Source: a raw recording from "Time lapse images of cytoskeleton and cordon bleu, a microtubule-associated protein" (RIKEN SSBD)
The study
The authors ask how microtubules affect condensate formation and actin assembly by the actin nucleator Cobl (cordon-bleu) at epithelial junctions. They use cell recordings and cell-free assays with purified proteins.

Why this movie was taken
It is one of several cell-free TIRF recordings of actin polymerization, made to compare actin alone, actin + microtubules, and actin + Cobl + microtubules. This is an actin + microtubules replicate without Cobl, apparently number 1. Monomers of 1 µM rabbit skeletal muscle actin (20% Alexa Fluor 488-labelled, grey) were mixed into polymerization buffer with 8 µM taxol-stabilized microtubules; concentrations are from the general protocol. Only actin is imaged; the microtubules are not visible. Room temperature, 0.5% methylcellulose, glass coated with inactivated (NEM) myosin to tether filaments. One panel, 512 × 512 pixels, 0.16 µm per pixel (field 82 µm); 91 frames, 10 s apart, 0 to 15 min. Time 0 is the first frame; the delay since mixing is unknown. TIRF shows only what is near the glass. Lightly smoothed, fixed contrast, no bleach or drift correction; brightness is not comparable between movies.

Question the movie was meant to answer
How does actin assembly proceed over time when microtubules are present but Cobl is absent?

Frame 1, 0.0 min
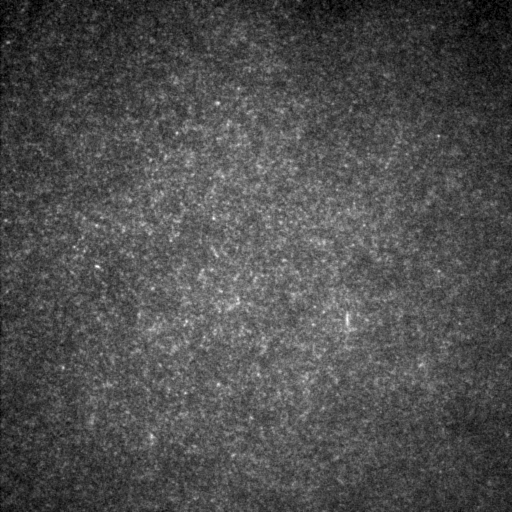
Purified muscle actin is at the start of spontaneous assembly here, with most of it still monomeric. Actin monomers polymerize in two steps. Dimers and trimers fall apart quickly, so nucleation is slow, but once a stable seed forms, its barbed end elongates readily. From other work, 1 µM actin lies well above the barbed-end critical concentration of about 0.1 µM and should add roughly 10 subunits per second, or 1.5-2 µm per minute. Cobl, which would bypass the nucleation step, is absent. The experiment therefore asks whether the unlabelled, taxol-stabilized microtubules change how many filaments appear, how fast they grow or how they are arranged. Inactivated myosin holds filaments on the glass and methylcellulose limits their drifting away, so filaments should become visible as they form or land there.

At this moment the surface carries almost no polymer. A diffuse, grainy haze, probably free labelled monomer plus camera noise, dominates, and its fall-off toward the edges reflects uneven illumination. One short rod, about 3 µm long, and a fainter one or two are probably early filaments; at the expected rate the longer would be a couple of minutes old, consistent with some delay after mixing. The scattered bright specks could be short oligomers or aggregates. No filament alignment yet hints at the hidden microtubules.

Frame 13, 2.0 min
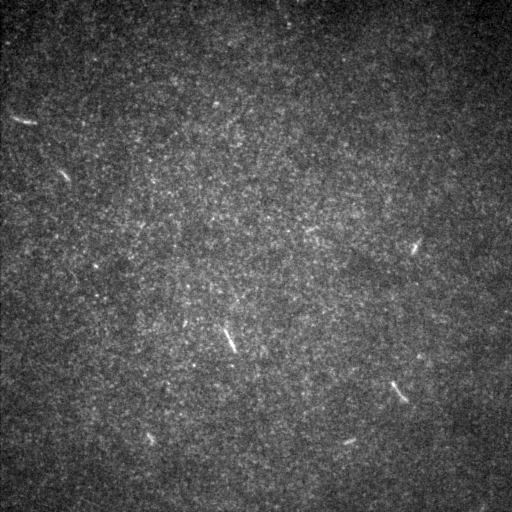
Actin is still in its slow, nucleation-limited phase, but polymer is beginning to build up at the glass. About seven or eight short filaments are now visible, against one to three at the start, and the longest are about 4 µm. These probably formed and elongated in solution before landing, because some appear already several micrometres long, so arrivals at the surface are not a direct count of nucleation.

Tethering is weaker than I implied earlier: the initial rod turned and moved within 20 s, then left the surface, and the rods that followed also appear briefly or shift position. One speck toward the lower left stays in place while changing orientation and is now a rod about 2 µm long. It is probably a filament held at one point and growing, though tilt out of the TIRF layer could hide part of its length.

Filaments remain separate and variously oriented, with no bundles or tracks to suggest alignment along microtubules. Without an actin-only comparison, any microtubule effect on nucleation cannot be judged.

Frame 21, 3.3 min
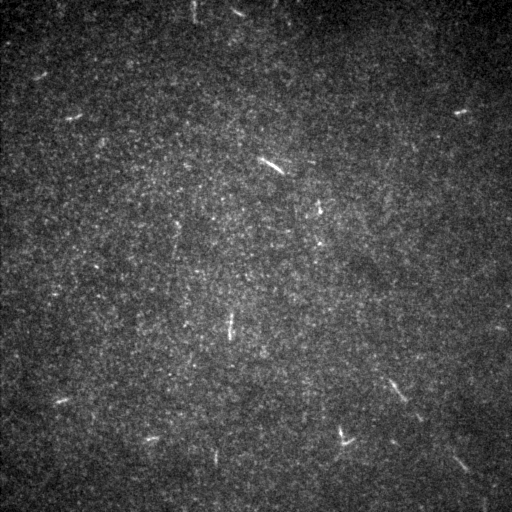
Actin filaments are now accumulating at the glass: about 15 are visible, roughly double the earlier count, while most of the field is still haze with no sign of a network. Numbers rise faster than lengths. A 4-5 µm filament above the field's centre appeared within 10 s, so it was almost certainly captured after growing in solution rather than assembled on the spot. Others stay anchored and pivot, probably held by a single inactivated myosin; the one right of centre swung through several angles and then left.

Anchored filaments lengthen less than I predicted: the lower-left rod reached only about 2.5 µm, and the long lower-right filament changed little. Slow elongation or ends tilting out of the TIRF layer could explain this.

One roaming filament bent and straightened, as thermal motion bends flexible actin. The V-shaped pair toward the bottom formed when a second filament appeared beside an anchored one. Without Arp2/3, it is probably a chance contact, not a branch. Filament orientations still show no microtubule-like tracks.

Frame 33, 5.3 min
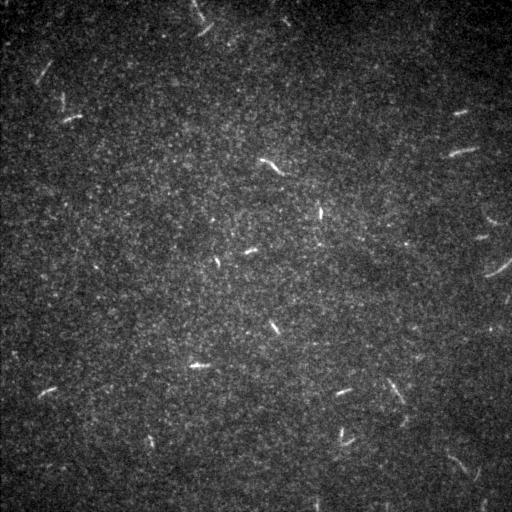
Actin polymer keeps building at the glass, mainly through more filaments rather than much longer ones: about 25 are now visible, up from about 15. Some seeds must still be maturing in solution, but capture of existing filaments also raises the count.

Filaments that stayed put allow a fairer growth estimate. The lower-left rod and the one at upper left gained under 1 µm in 2 min, and the V-shaped pair and the upper-right rod hardly changed. That is well below my predicted 1.5-2 µm per minute. The active monomer concentration may be lower than assumed, or growing ends may lie outside the TIRF layer.

One central filament, followed as probably the same one, turned, bent and drifted several micrometres before being caught. It then went from nearly 5 to about 3 µm visible within 20 s, too fast for ordinary end depolymerization. One end probably lifted off the glass, though breakage is possible.

The filaments remain separate and variously oriented, with no sign of microtubule-guided bundling.

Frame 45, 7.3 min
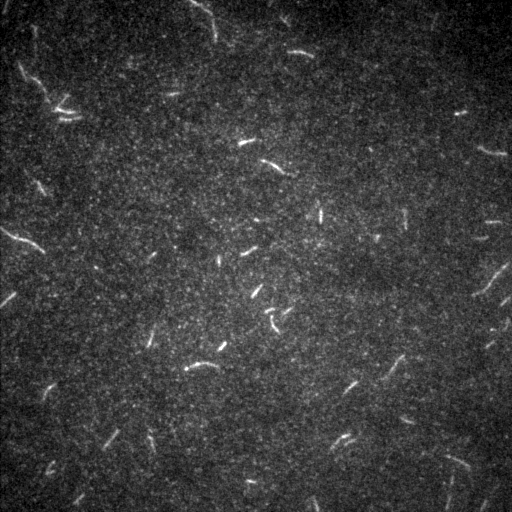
Actin is still accumulating at the glass, and faster: roughly 45-50 filaments are visible, nearly double the earlier count, through continued nucleation in solution plus capture. A long left-edge filament, for example, arrived already about 7 µm long.

Anchored filaments gain visible length in steps rather than steadily, which points to polymer moving into and out of the TIRF layer. The lower-central filament regained its former 5 µm within 10 s of its shortening, so its end had lifted off the glass rather than broken, and it then grew little. One arm of the V-shaped pair went from about 2.7 to 4 µm within 30 s as it swung round, then stalled. The anchored rod near the bottom left showed a faint tail that took it from about 2 to 5 µm, but the tail faded again within a minute. Ends are therefore partly hidden, yet the settled lengths still imply slow elongation. The short upper-right rod barely changed, perhaps because its barbed end is blocked.

At the top, two neighbouring filaments now look like one kinked filament, from annealing or overlap. Elsewhere contacts are fleeting: a short rod crossed the left-edge filament and separated within 20 s. This argues against strong cross-linking; microtubule tracks remain undetected.

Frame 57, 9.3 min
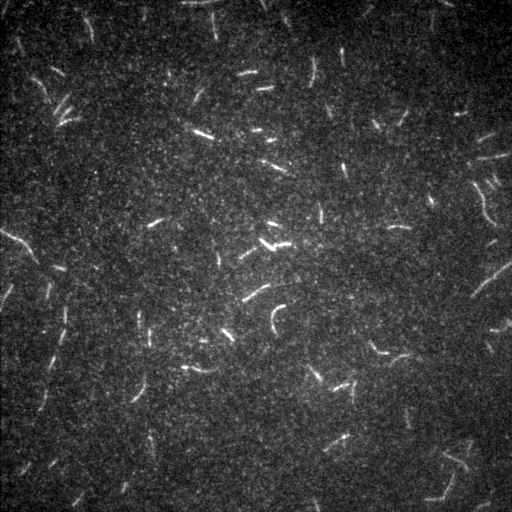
Actin polymer is still accumulating at the glass, mostly as newly captured short filaments: roughly 70-80 are visible, up from 45-50. Anchored filaments grow modestly, with several central rods gaining about 1 µm or less in 2 min and the upper-right rod still unchanged.

End-to-end joining now adds length as well. One central filament went from about 3 to 6 µm within 20 s as a short neighbour disappeared into it, then stayed whole while curling into a hook. Half a minute later, just above it, two rods of about 3 and 2 µm were replaced within 10 s by one filament of about 5 µm, their combined length, which has also bent and turned as a unit since. Annealing, which is well established for pure actin in vitro (PMC9252579), fits both best. The kinked filament at the top has instead come apart into two pieces, so overlap explains that one. The V-shaped pair lost one arm, which faded first, so bleaching or lifting may have hidden it.

Near the left edge, four short segments lie along one gentle curve of about 17 µm. The two middle ones have been pivoting against each other since 8.3 min and the rest came into line only within the last 10 s, so chance alignment fits better than a stiff microtubule.

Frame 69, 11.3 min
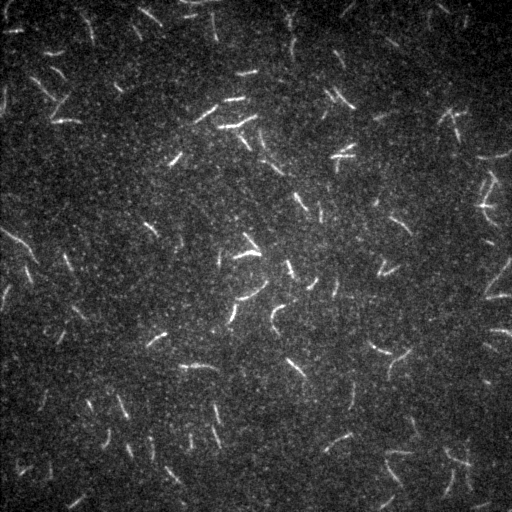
Actin polymer keeps accumulating at the glass, still mainly by capture of short filaments: roughly 90-100 are visible, up from about 70. Filaments anchored throughout, including the hook, the long left-edge filament and several central rods, gained little. Slow or hidden barbed ends would explain this; approaching monomer depletion is possible, but continuing arrivals do not measure the free pool.

The candidate track near the left edge has broken up. Its segments were out of line within 20 s and dispersed afterward, so chance or intermittent contact now fits better than stable microtubule guidance.

In the upper centre, two arms joined as an L became one nearly straight filament of about 6 µm within 20 s and stayed whole, consistent with annealing or a bent filament relaxing. A shorter filament crossed it and then moved off.

Crowding now allows longer contacts. A central V has kept its vertex for over a minute, and several filaments overlap near the right edge. Shared tethering could hold them without a cross-linker.

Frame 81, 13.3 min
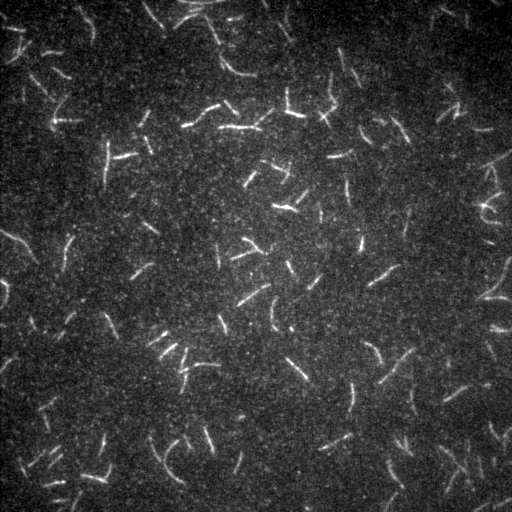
Actin polymer continues to collect at the glass at a fairly steady net rate of about 9 filaments per minute: roughly 110-120 are visible, up from 90-100, with some leaving. Most newcomers are still only about 3-5 µm long. The long left-edge filament barely changed, while a central anchored rod gained about 1 µm at most, so capture still outpaces visible elongation.

Crowding makes contacts frequent, and they fall into two kinds. Passing contacts separate: the curved central filament lined up with a neighbour, then parted from it. Others hold without fusing: the 6 µm upper-central filament seemed to reach 9-10 µm, but it was meeting a dimmer, separate filament, which has stayed attached near its end for over a minute while the angle between them changes. A jump in length therefore counts as annealing only if the product then moves as one filament. The hook passes that test, because it straightened to about 6 µm without coming apart.

The central V also persists, but its angle opened and one arm now extends past the contact. Two independently pivoting filaments held at one place explain both pairs better than a rigid branch. A few rods lie roughly parallel at lower left, yet orientations overall remain mixed, with no lasting microtubule track.

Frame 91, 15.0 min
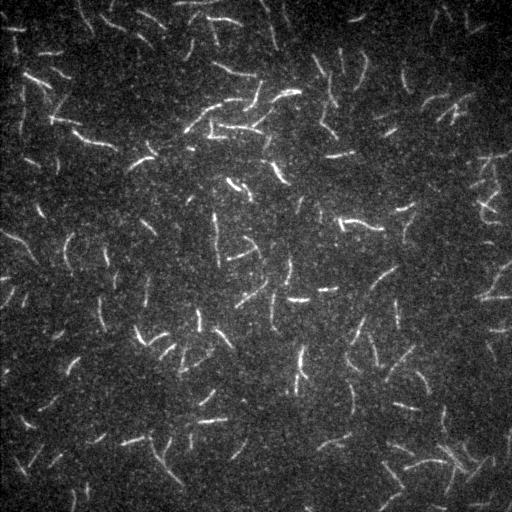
Actin polymer is still accumulating when the recording ends: roughly 125-140 filaments are visible, up from 110-120, with no plateau. Long-anchored filaments, including the left-edge one and the diagonal central rod, gained little, so capture from solution still outweighs growth seen on the glass.

One central rod went from about 4 to 8-9 µm in the last 10 s, too fast for elongation. A second rod of similar length lay in line with it just before, and the combined length matches, so annealing or simple end contact would fit; the recording stops too soon to tell.

Contacts now range from brief to lasting. The T-shaped pair at upper left came apart within about 30 s, but its short arm then met an anchored rod and held a V with it for about a minute. The central V persists, the dim filament is still attached to the upper-central one after 3 min, and near the right edge a short rod has stayed crossed over a long, folding filament throughout. Shared tethering points would hold such pairs without a cross-linker.

Without Cobl, actin therefore forms scattered, flexible filaments, with no network or lasting microtubule-like track. Whether microtubules altered nucleation still requires the actin-only comparison.

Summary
Purified actin slowly formed seeds, which elongated, and the resulting filaments were caught on the glass by inactivated myosin. At 0 min only one to three short rods stood out from the haze. About 15-20 filaments were visible at 3.3 min, 45-55 at 7.3, 90-100 at 11.3 and 125-140 at 15.0 min. Net accumulation rose from roughly 5 per minute early on to about 9-12 per minute after 5 min, without a plateau.

Many filaments arrived already several micrometres long, so solution growth and capture explain most of the increase. Anchored filaments lengthened slowly, typically by about 0.2 µm per minute, and mean visible length rose only from about 3 to 4.5 µm. A few sudden gains came from end-to-end joining: two at 8.2-8.8 min gave filaments that stayed whole for minutes. Filaments pivoted, bent and sometimes left. As the surface filled, many contacts separated, but several pairs stayed in contact for 3-5 min. One apparent track at 9.3 min lasted a single frame. By the end actin formed scattered filaments with mixed orientations, without a connected network.

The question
Without Cobl but with microtubules present, actin assembles after a slow start into separate filaments that accumulate for the whole 15 min. Compare 0.0, 3.3, 7.3, 11.3 and 15.0 min. It shows no lasting alignment or bundling along microtubules, although these are not imaged. That is not surprising without a linker; in other work tau guided actin along microtubules (PMC4421749).

Companion recordings place this time course. About 50 filaments were visible by 7.3 min here and in a second microtubule replicate, against 6.3 and 8.3 min in two actin-alone recordings. End counts were about 130 and 170 with microtubules and about 200 and 70 without. Microtubules therefore cause no change larger than the spread between replicates. With Cobl and microtubules, two recordings passed 50 filaments by 1.3 and 3.7 min and became far denser, so rapid assembly goes with Cobl. A small microtubule effect cannot be excluded, because replicates are few, mixing delays are unknown and surface counts mix nucleation with capture. Cobl without microtubules was not compared.

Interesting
1. Anchored filaments grew several times more slowly than the expected 1.5-2 µm per minute. The same slow growth occurs with actin alone, so microtubules are not the cause. Inactivated myosin is also unlikely, because it leaves the barbed-end rate normal in other work (PMC4375888). Hidden ends contribute, but newcomers after about 12 min were still only about 3-5 µm long, so low active monomer is more likely. The slow growth is fairly secure, the cause uncertain. Add a second actin colour midway to mark growing ends, and measure the polymerizable fraction.

2. Net accumulation stayed nearly constant after about 5 min. Continued nucleation, fragmentation or delayed landing of an existing pool could sustain it. Confidence is moderate, because crowding and joining blur the counts. Compare pyrene-actin assembly with landing of preformed, stabilized filaments.

3. A few contacts lasted while others separated: the central V and a crossing at the right edge for about 5 min, and an upper-central pair for 3 min. Their angles changed, so they are not rigid branches. Myosin clusters could hold both filaments, as could hidden microtubules or aggregates. I favour shared tethering, with low confidence. Image labelled microtubules and myosin alongside actin, and compare contact lifetimes without microtubules.

